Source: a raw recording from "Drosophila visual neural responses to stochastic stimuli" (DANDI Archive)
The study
The authors image neurons of the motion-detection circuit in the optic lobe of living fruit flies by two-photon microscopy while the flies view visual stimuli. They alter ion channel expression in single cell types to ask how the timing of excitatory and inhibitory inputs relates to the speed tuning of the direction-selective T4 and T5 cells.

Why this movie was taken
It is one of many recordings of input neurons, collected to compare response dynamics in control and manipulated flies. This is a female control fly with no manipulation listed. Tm3 neurons, excitatory medulla inputs to T4, express GCaMP6f (brighter when calcium rises; 930 nm excitation). There is one fluorescence panel. The clip covers 0 to 59.69 s in 195 frames, about 0.31 s apart, each averaging 4 raw frames (7585-8364 of 10105), so faster changes are blurred. Times assume 13 Hz; the series header says 3 Hz, taken to be an error. The visual stimulus and its timing in this clip are not stored. Stripes or uniform flicker are probably stray stimulus light. Stored frames appear already motion-corrected, which can leave black margins and jumps; bleaching is uncorrected. Contrast is fixed, smoothing is 1 px, orientation may be rotated or mirrored, and scale is not recorded. No structures are labelled. The excerpt was not chosen for its content and may be uneventful.

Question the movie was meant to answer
Does calcium in control Tm3 neurons change over time during a visual stimulus session, and if so, where and with what time course?

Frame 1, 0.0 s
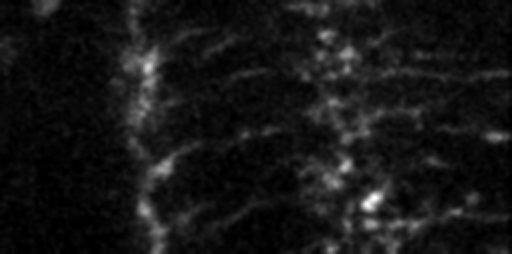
Tm3 neurons carry brightness-increment (ON) signals through the medulla. Known from other work, each receives input largely from lamina neuron L1, arborises in several medulla layers, excites T4 dendrites in layer M10, and sends its axon on to the lobula. T4 compares this excitation with differently timed inputs, including inhibition, to extract motion direction, so the time course of Tm3 calcium matters for speed tuning. GCaMP6f follows that calcium, although frame averaging will blur fast responses.

Here the Tm3 population shows the layered architecture of the medulla. Thin neurites run roughly parallel between a narrow, nearly continuous arbor layer and a broader layer of separate, bouton-like varicosities, then continue beyond it. A rounded profile outside the narrow layer could be a cell body; if so, that side is probably distal and the narrow layer may be M1, with the varicose layer around M4–M5, but the layers are unlabelled.

GCaMP6f is brightest in a few varicosities and in patches of the narrow layer, while the connecting neurites are dim. This may reflect higher calcium, but also more membrane-enclosed volume, sensor expression or focus. One frame cannot separate rest from response; it is the baseline for comparison.

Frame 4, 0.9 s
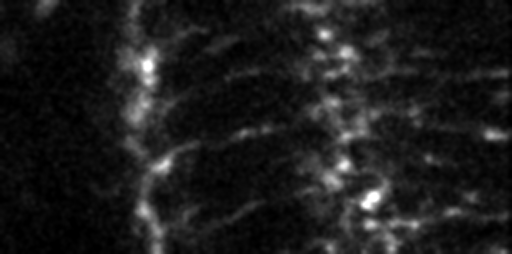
The Tm3 neurons brighten together in this first second, by roughly 40% in both arbor layers, which fits a shared calcium rise, although small tissue movement is mixed into it. The narrow layer steps up by 0.3 s and ends higher still at 0.9 s. The varicosities follow less evenly: the brightest one stays near its starting level until 0.6 s, then gains about a third in the last frame.

The main neurite between the layers brightens too, by about two thirds, while the probable cell body does not. That spread along the cells, without a matching change at the cell body, is more than refocusing of a few terminals would give. However, terminals and thin neurites look softer in the middle frames and sharper in the last, so movement within an averaged frame probably adds to the step at 0.9 s.

The same varicosities stay brightest, which fits stable differences in volume, expression or resting calcium. A real response should persist or recur while the neurite outlines hold still.

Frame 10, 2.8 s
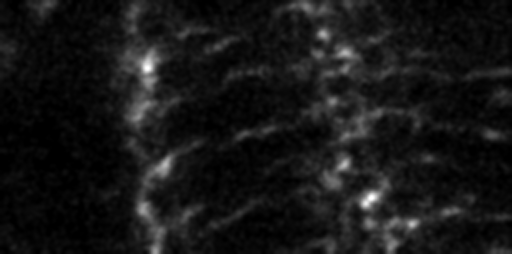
The Tm3 arbors may have gone through a weak, shared calcium fluctuation, but it is not yet a convincing response. The narrow arbor layer dims by 1.5 s, brightens at about 2.2–2.5 s, then drops again within one frame at 2.8 s. Many varicosities in the broader layer follow roughly the same course, so the brightening at 0.9 s was not the start of a sustained rise.

A brief calcium rise cleared by pumps and buffers could produce this, since GCaMP6f can lose much of its signal within a few tenths of a second. Sharing across layers would fit Tm3 cells driven together by their ON inputs, though the stimulus is unknown. However, thin neurites also sharpen and fade, and the dark background falls at 2.8 s, so focus shifts and changing stray light probably contribute.

The same terminals remain brightest, again favouring stable differences between sites over selective activation.

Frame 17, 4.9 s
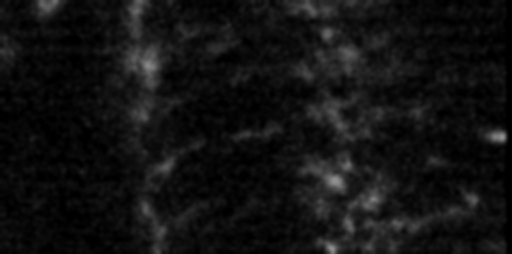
The Tm3 neurons drop toward a low-signal state here, most plausibly as calcium clears from both arbor layers, with some tissue movement on top. After a brief brightening at 3.1 s, the narrow layer and many varicosities dim by 3.7 s. Both layers partly recover at 4.0–4.3 s, then lose nearly half their signal (narrow layer) or more than a quarter (broad layer) by 4.9 s. The main neurite between the layers largely holds through the first dip but loses over a third of its signal by 4.9 s, so the final loss runs along the cells and is not confined to terminals that changed shape.

The pattern also changes. The formerly brightest varicosity elongates, then dims until a neighbour, which loses much less, outshines it. Swellings farther along two axons and the probable cell body brighten while the arbors dim. A shared calcium fall would not raise those sites, so tissue moving through focus probably contributes, or their calcium follows a different course. The margin exposed by motion correction shows sideways movement, which does not itself establish a depth change.

The brightness ranking of terminals therefore depends on the state of the arbors as well as on stable differences between sites.

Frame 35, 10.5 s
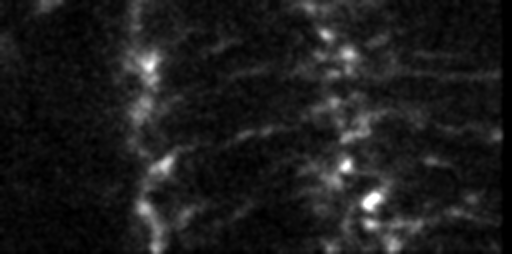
The Tm3 neurons now give the best candidate so far for a shared calcium rise. They first finish falling: by 5.8 s both layers have lost most of their raised signal, and they then stay nearly flat until 8.6 s, with the narrow layer at about a quarter of its early peak. A steady low level after a quick fall looks more like calcium back at rest than tissue drifting slowly out of focus.

The narrow layer then brightens about 2.5-fold between 8.6 and 9.5 s, holds until 10.2 s, and gains another 40% or so within one frame at 10.5 s. The leading varicosity follows the same steps. The first step sharpens compact varicosities and long neurites and leaves the terminal that led at 4.9 s secondary to its neighbours, so some return to focus is possible; a terminal that changes little would also be overtaken when the others fill with calcium. In the second step outlines largely hold. The background nearly doubles in that frame, but its gain is only about a tenth of that in the main narrow-layer patch, and the probable cell body does not brighten.

Shared ON input could drive both layers. Brighter stray stimulus light arriving with the second step would fit this, but the stimulus record is missing.

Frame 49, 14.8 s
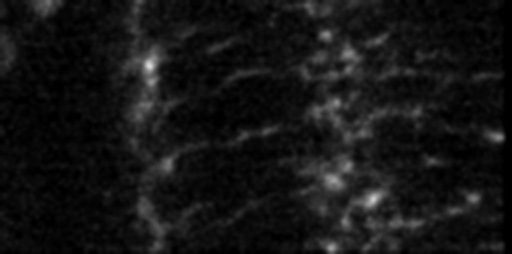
The Tm3 arbors hold a raised but fluctuating signal for about four seconds, then lose much of it within roughly 0.6 s, probably through falling calcium with some change in imaged depth. From 10.5 to 14.2 s the leading varicosities keep nearly the same outlines. The narrow layer dips by a quarter to a third near 12.3–12.9 s and again at 13.8 s, recovering in between, as a varying shared drive would produce.

From 14.2 to 14.8 s the narrow layer, the main neurite and the leading varicosity each lose roughly 35–40%, and the compact varicosity nearly half. A loss shared by terminals and the neurite that joins the layers is what calcium clearance should give, and GCaMP6f can fall this fast.

The adjoining patch loses only about a quarter, while one axonal swelling and the probable cell body brighten. That repeats the pattern of 4.9 s, and the brightening sites suggest that tissue also moved through focus, or that calcium in those compartments follows a different course. Less responsive sites would come to stand out even without movement, so the redrawn look alone does not count against a calcium fall.

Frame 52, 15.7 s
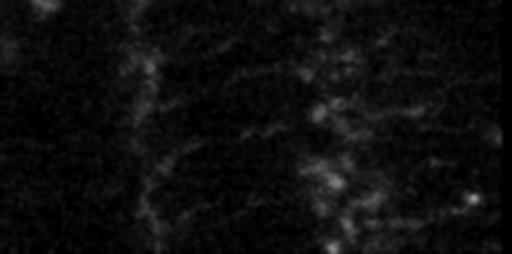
The Tm3 neurons continue to lose signal through both arbor layers, and a shared fall in calcium can account for most of it. The narrow layer drops by nearly 40% by 15.1 s and its main patch fades further by 15.7 s. The leading and compact varicosities in the broad layer also halve over this time, as does the main neurite between the layers, while the patch beside them loses less than a third. Outlines largely hold in the first step, as calcium clearance would allow; the background darkens slightly, so stray light contributes a little.

A few sites behave differently. A varicosity in the middle of the broad layer becomes more distinct, and a swelling farther along one axon brightens at 15.7 s, which a shared fall does not explain; movement through focus or separate calcium signals could. A similar swelling on a neighbouring axon, still bright at 15.1 s, nearly disappears, but it lies against the strip blanked by motion correction and is probably cut off by sideways movement. It is therefore no evidence that neighbouring Tm3 axons respond differently.

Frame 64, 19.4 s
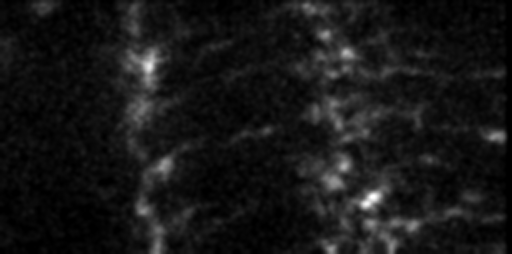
The Tm3 arbors sit in a low-signal state for about three seconds, then brighten abruptly in both layers between 18.8 and 19.4 s. Until then the narrow layer only flickers and is weakest at 18.8 s. It then brightens along its whole visible length, with its main patches in nearly the same places. A shared ON drive opening voltage-gated calcium channels could do this, and GCaMP6f is fast enough.

Depth has probably changed too. In the broader layer one varicosity becomes dominant while the leader at 18.8 s gains only a little and is redrawn beside a sharper neighbour. Axons beyond become traceable further, one axonal swelling fades, and the probable cell body dims slightly. As at 8.6–10.5 s, both layers rise together without the cell body, so the pattern recurs, but so does the redrawing.

The axonal swelling that nearly vanished at 15.7 s was back by 16.3 s and stayed, so that loss was probably movement near the image margin rather than a calcium difference between axons.

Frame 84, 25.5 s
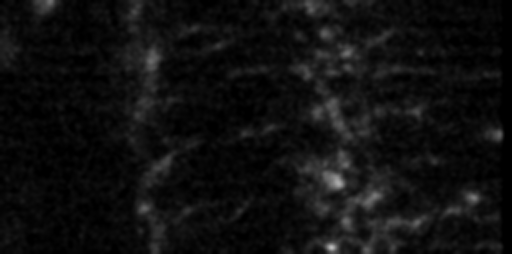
The Tm3 arbors now show clear calcium-like modulation, then fall again. Both layers brighten further to about 20.3–20.6 s, dim by 22.5 s, when the narrow layer has lost nearly half, and recover by 23.4–24.0 s. The dominant varicosity and main narrow-layer patches largely keep their outlines, and the probable cell body does not dim with them at 22.5 s. Calcium falling and re-entering through shared ON drive fits this better than movement.

By 24.6 s the dominant varicosity collapses, its neighbour leads, and the cell body stands out, as at 14.8 s. The narrow layer keeps falling to 25.5 s, while the neighbouring varicosity loses little. The main neurite between the layers fades along with the arbors, so the loss is shared along the cells even though a few sites escape it.

The brightenings near 9.5 and 19.4 s and the falls near 4.9, 14.8 and 24.6 s suggest a roughly 10 s cycle. The dark background offers a hint to its cause: it stays nearly steady while the arbors are low, but flickers widely while they are raised, at 2.8–3.7 and 21.8 s dropping below its low-state level with the arbors still bright. Out-of-focus Tm3 fluorescence would not do that. Flickering stray stimulus light would, so a periodic stimulus, with calcium and perhaps some movement following it, is more likely than spontaneous rhythmic movement.

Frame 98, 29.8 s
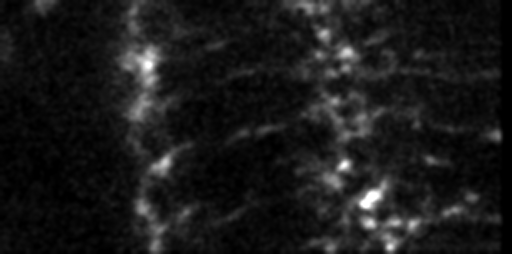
The Tm3 arbors brighten again on the expected schedule, which supports the roughly 10 s cycle: rises now begin near 9.2, 19.1 and 29.2 s. Both layers first fade to a low at about 28.0 s, and the narrow layer's main patch recovers somewhat by 28.3 s.

The rise then comes in two steps. By 29.2 s both layers have gained, the narrow one by about half over 28.9 s; an elongated varicosity takes over from its neighbour, whose signal barely changes, and a swelling farther along an axon fades. Calcium entering the responsive terminals would change the ranking in this way, although the fading swelling suggests that some tissue also shifted. By 29.8 s the narrow layer brightens strongly and many varicosities gain too, mostly within the outlines they had at 29.2 s, while the probable cell body does not brighten.

This second step comes in the same frame as a brighter background, as the second step did at 10.5 s. Stray stimulus light brightening as the arbors do would fit ON drive opening calcium entry, and makes rhythmic movement alone a weaker explanation of the cycle. The stimulus itself is not recorded, so this remains an inference.

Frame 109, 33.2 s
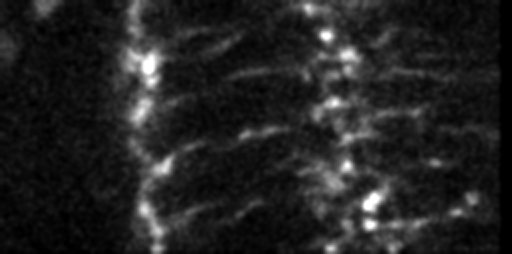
The Tm3 arbors go through another shared fall and recovery in signal, plausibly calcium entry pausing and resuming as common ON drive changes. Both layers dim by 30.5 s, recover at 31.1 s, then lose roughly a quarter within 0.3 s at 31.4 s, when the elongated leading varicosity loses over a third. They regain it more gradually, by about 32.6 s. Terminals and narrow-layer patches keep their positions and neurites stay traceable, so a large depth change is unlikely.

The background also falls at 30.5 and again at 31.4 s, both times below the level it has when the arbors are low. That drop cannot be lost Tm3 fluorescence, since the arbors remain well above their low state; it probably marks dimmer stray stimulus light. Tm3 signal falling in the same frames is what an ON neuron following the light would show.

The climb to 33.2 s brings the brightest narrow layer so far, together with the brightest background. The probable cell bodies gain as well, and a swelling at the image margin disappears, so some movement or out-of-focus light is mixed in. Similar dips came near 12.3–13.8 and 22.5 s, at different delays after each rise, so they look more like a changing drive than a fixed phase of the cycle.

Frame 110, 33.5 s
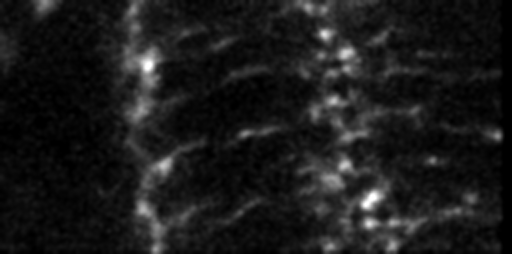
The Tm3 neurons lose signal mainly in the narrow arbor layer within one frame, reversing much of the last rise, and calcium falling as ON drive weakens is a good candidate. The narrow layer drops by about a quarter, more in the patches beside its main one. In the broad layer the leading varicosity loses less than a tenth and the others dim modestly, while the main neurite fades by about a fifth and the clearer probable cell body persists.

The background halves in this same frame, as it fell with the arbor dips at 30.5 and 31.4 s, so dimmer stray stimulus light probably accompanies the loss. GCaMP6f can fall substantially in 0.3 s, and Tm3 compartments need not change together; input and clearance may act sooner in the thin distal arbor.

Some movement is present too: the swelling at the image margin returns, which fits a sideways shift, and an axon beyond the broad layer is traced more smoothly. This can account for part of the change in crispness, and the quick reversal shows that the 33.2 s peak was brief.

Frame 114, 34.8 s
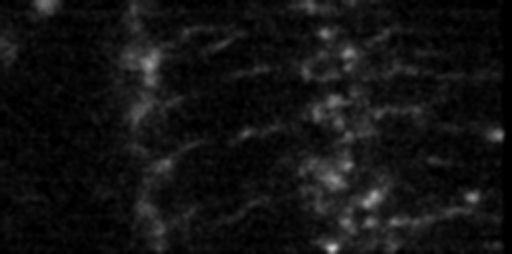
The Tm3 arbors lose signal in both layers on the roughly 10 s schedule, probably through falling calcium, with some change in imaged depth as near 4.9, 14.8 and 24.6 s. They first hold, and the narrow layer partly recovers at 33.8 s. Most of the loss then comes between 34.2 and 34.8 s.

The step to 34.5 s dims the narrow-layer patches and leading varicosity largely within their outlines, as calcium clearance would when shared ON drive stops. By 34.8 s the narrow layer is faint and diffuse, the leading varicosity no longer dominates, and the main neurite has lost about a third since 34.2 s. The neighbouring broad-layer patch loses only about a fifth, a varicosity at the tissue margin brightens, and the probable cell bodies and axonal swellings stand out. The sites that persist can lead simply because the others dim; the one that brightens still points to some movement, or to a different calcium course.

The background settles at the same time to the level it kept through earlier low states. This fourth recurrence therefore fits the end of a flickering stimulus better than rhythmic brain movement alone, though no stimulus record confirms it.

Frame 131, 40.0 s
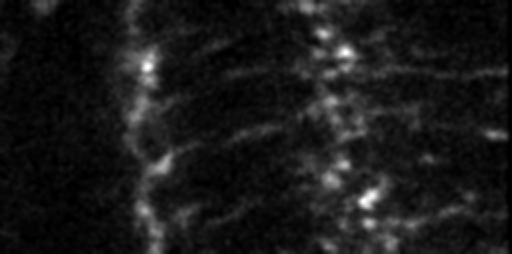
The Tm3 arbors stay in their low-signal state for about four seconds, then brighten sharply in both layers between 39.1 and 40.0 s, a fourth rise on the roughly 10 s cycle. The low state is uneven only on a small scale: the narrow layer is faint at 36.6 s, recovers slightly, and is faint again near 38.8–39.1 s.

This rise gives good evidence for calcium entry. The narrow layer brightens more than threefold along its length with its patches in place, the main neurite gains even more, and the probable cell body does not follow. Shared ON drive would fit, and the background brightens sharply at 39.7 s during the rise, as stray stimulus light would.

At 39.1 s one axonal swelling and the varicosity at the tissue edge are also weak, but the whole image is dim in that frame and the edge varicosity has regained its brightness by 40.0 s, so this does not show an earlier depth shift. Some movement may still contribute, because the diffuse broad-layer patch resolves into compact varicosities as the elongated one regains dominance. The strength of this rise also argues against bleaching as the main cause of the earlier loss.

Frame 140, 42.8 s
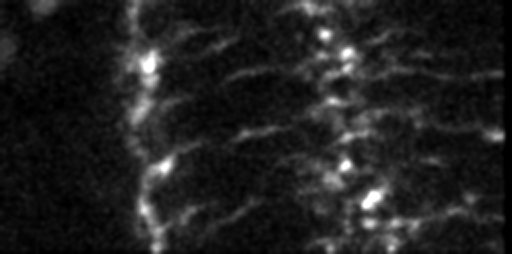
The Tm3 arbors dip and recover together again, plausibly because shared ON drive, and with it calcium entry, weakens and then returns. Both layers first climb to a peak at 40.3 s, then the narrow layer loses over a third by 41.2 s, while the neurite joining its lower patch stays traceable. Varicosities in the broader layer dim less, and the elongated one keeps its lead. Both layers then recover unevenly, with a smaller dip at 42.2 s, and by 42.8 s the main narrow-layer patches exceed their 40.0 s brightness in nearly the same places, which fits calcium re-entry.

The main neurite between the layers dims less than the arbors during the dip, as it also did at 22.5 and 31.4 s, so its calcium may follow the drive more slowly. The narrow-layer patches soften during the dip, and by 42.8 s several neurites and the probable cell bodies are clearer, so a little movement may also contribute.

Dips near 22.5, 31.4 and 41.2 s come roughly two to three and a half seconds after each rise, and other dips fall elsewhere. That spread suggests a fluctuating drive within each raised period, not a fixed second phase of the cycle.

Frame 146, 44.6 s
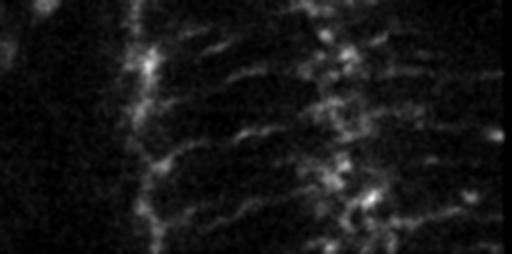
The Tm3 arbors lose nearly half their narrow-layer signal within one frame, at 44.6 s, the fifth loss on the roughly 10 s cycle (near 4.9, 14.8, 24.6, 34.8 and now 44.6 s). Falling calcium is the most likely main cause, with some tissue movement.

Before that, the narrow layer weakens to 43.7 s, then both layers rise by 44.3 s above their level at 42.8 s, and the main narrow-layer patch reaches its brightest value yet. The elongated varicosity stays near the top of the broad layer throughout.

At 44.6 s the narrow-layer patches fade nearly in place. The main neurite and the elongated varicosity each lose about a third, the compact one 40% and its diffuse neighbour about a quarter. A drop shared in this way along the cells, from a peak and without large changes of outline, is what clearance after ON drive stops should give; GCaMP6f is fast enough. The probable cell body instead brightens, and one axonal swelling was already clearer at 44.0 s, before the drop. Those changes suggest a small depth shift, or a slower calcium course in these compartments, beneath the main loss.

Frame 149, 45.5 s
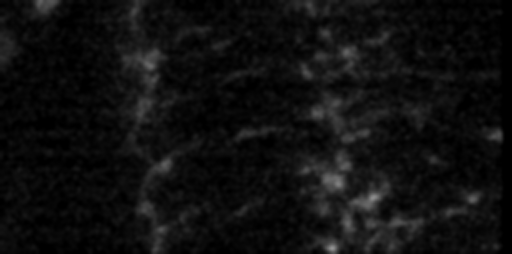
The Tm3 arbors continue into their low-signal state, and this second step again fits falling calcium. The main narrow-layer patch first holds, even brightening slightly at 44.9 s, then dims in two steps by 45.2 and 45.5 s, with its neighbouring patches fading nearly in place. The main neurite loses about 40% between 44.9 and 45.5 s. Varicosities in the broader layer lose signal less steeply, and the elongated one no longer clearly leads.

The probable cell body and an axonal swelling, both prominent since the drop, stay visible as the arbors dim. Calcium pumps and buffers clearing the arbors after shared ON drive weakens could explain this, since the cell body has responded little throughout. Several neurites thin or blur, so some movement remains possible. The background returns by 45.5 s to the steady level of earlier low states, as it would if a flickering stimulus had stopped.

The narrow layer's steepest loss also came after the first change in the broad layer near 15 and 25 s. The two layers may be cleared or driven on slightly different time courses.

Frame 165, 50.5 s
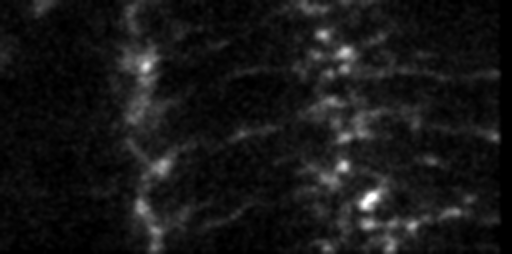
The Tm3 arbors stay in their low-signal state until about 48.9 s, then brighten in both layers, the fifth rise on the roughly 10 s cycle, though this one is interrupted. The low is deepest at 47.7 s, when the narrow layer almost vanishes. The first rise reaches a peak at 49.5 s, about twice the 48.9 s level in the narrow layer; both layers then fall back, the narrow one by nearly a third, to a trough at 50.2 s before rising again, and higher, by 50.5 s.

In the first step the swelling near the image margin dims as the elongated varicosity regains dominance, its formerly leading neighbour weakens and compact varicosities emerge, so returning tissue may contribute. The fall and second rise take place largely within the same outlines: the narrow-layer patches and elongated varicosity dip and recover in position while the main neurite keeps its brightness. Calcium entry pausing and resuming under shared ON drive fits this better than movement.

The background falls at 49.8 s and is brighter again at 50.5 s, as in earlier dips, so the interruption probably reflects a dimmer moment in the stimulus.

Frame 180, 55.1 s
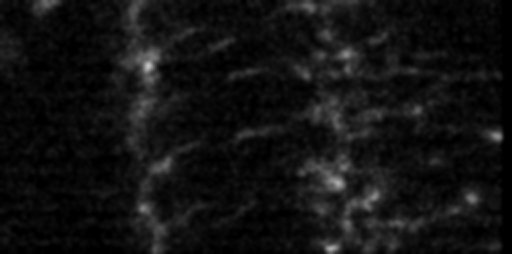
The Tm3 arbors hold a raised, strongly fluctuating signal for nearly four seconds, then fall between 54.5 and 55.1 s, the sixth such loss on the roughly 10 s cycle, probably as calcium clears. Within the raised period both layers peak at 53.2 s, lose about a third by 53.8 s, recover by 54.2–54.5 s, and the narrow layer takes full part, its main patch almost halving and then regaining more than it lost. Terminals keep their outlines and the main neurite barely changes, which fits ON drive weakening and returning. The background falls below its low-state level at 53.8 s, as dimmer stray stimulus light would.

From 54.5 to 55.1 s the narrow layer and the elongated varicosity lose about half their signal and the main neurite over a third. The elongated varicosity is left as a thin, bent process, which may be what remains visible once its calcium falls. The diffuse patch beside it brightens for a moment at 54.5 s, then returns to its earlier level.

The probable cell body and a swelling along one axon are brighter at 55.1 s than at 54.2 s, so tissue may also have moved through focus. Faint background stripes may be stray stimulus light.

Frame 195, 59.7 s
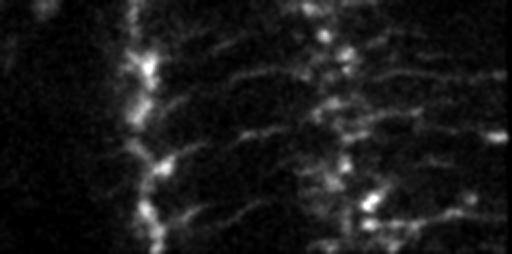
The Tm3 arbors complete another low phase and brighten in both layers, the sixth rise on the roughly 10 s cycle, probably calcium entry under shared ON drive. After the loss at 55.1 s the narrow layer fades to near invisibility by 56.3 s and stays there to 58.2 s, while the diffuse broad-layer patch and an axonal swelling keep their layout. A fall to a steady floor fits calcium clearance.

By 59.1 s the narrow layer partly recovers and the elongated varicosity begins to re-form. By 59.7 s the layer is about four times brighter than at 58.2 s, its patches mostly in place, the main neurite has more than doubled, and the probable cell body gains only about a fifth. Compact varicosities outshine the diffuse patch again, with some possible change in depth.

Over the clip, Tm3 signal therefore alternates in both layers between raised periods of about five seconds and lows of similar length, changing roughly threefold in the narrow layer and in most varicosities. The background flickers in the raised periods and is steadier in the lows. Calcium driven by a repeating stimulus explains this best; the stimulus record is missing, so it is not proved, and movement adds smaller changes.

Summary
Tm3 neurons relay brightness-increment (ON) signals through the medulla. From other work, they collect L1 input from several neighbouring columns (PMC4496578) and, with Mi1, make most synaptic contacts onto T4 (PMC5435463). Here their GCaMP6f-labelled neurites link a narrow arbor layer, possibly M1, to a broader layer of varicosities.

The arbors alternated between raised and low signal about every 10 s on the assumed clock, with about five seconds in each state. Both layers brightened near 9.5, 19.4, 29.2–29.8, 40.0, 49.5 and 59.7 s and fell near 4.9, 14.8, 24.6, 34.8, 44.6 and 55.1 s. The narrow layer, most varicosities and the neurites between the layers changed about threefold together; the cell bodies changed little. Calcium entry under shared ON drive, followed by clearance, is the best explanation. One broad-layer patch hardly followed, and axonal swellings and a varicosity at the tissue edge brightened somewhat as the arbors fell, so some movement through focus, or a different calcium course, lies beneath. Low levels and peaks were nearly as high late as early, so bleaching does not dominate.

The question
Yes: Tm3 signal changes strongly and repeatedly in both layers, with rises and falls taking about a second and raised periods that fluctuate. Three other control Tm3 recordings, one from the same fly and two from others, show the same 10 s alternation, so spontaneous rhythmic brain movement is an unlikely cause. The sideways shift recorded by motion correction does not follow the arbors' cycle. The dark background is steady in the lows and flickers in the raised periods, at times dropping below its low-state level while the arbors stay bright; within raised periods the arbors rise and fall with it, in the same averaged frame and the next. Stray stimulus light would do this, so the raised periods probably mark a flickering stimulus and the lows a steady screen. A calcium response to that stimulus is therefore likely, but the missing stimulus record keeps it an inference. Frame averaging hides fast kinetics.

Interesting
1. Raised signal lasting five seconds is notable because steady components of Mi1 and Tm3 electrical responses are only about 10–20% of the transient peak (PMC5737883). Repeated transients to a flickering light, merged by GCaMP6f and frame averaging, would explain it. I am fairly confident. Unaveraged frames with stimulus timestamps, and a steady light step for comparison, would test it.

2. Sites differ. Narrow-layer patches and most varicosities change about 2.5- to 3.6-fold, one broad-layer patch about 1.2-fold, and the neurites between layers climb through the raised period instead of stepping up. This could reflect input, calcium channels, clearance or unresponsive cells; it also explains much of the apparent redrawing at transitions. I am moderately sure of the pattern and unsure of the cause. A calcium-insensitive red marker with volumetric imaging of single Tm3 cells would separate calcium from depth.

3. Signal dips and recovers within raised periods (near 3.7, 12.9, 22.5, 31.4, 41.2, 50.2 and 53.8 s), often as the background falls and at no fixed delay. Tm3 following moment-to-moment light is more likely than adaptation or a fixed second phase. My confidence is moderate. Correlating the stored stimulus with raw-rate calcium would test it.

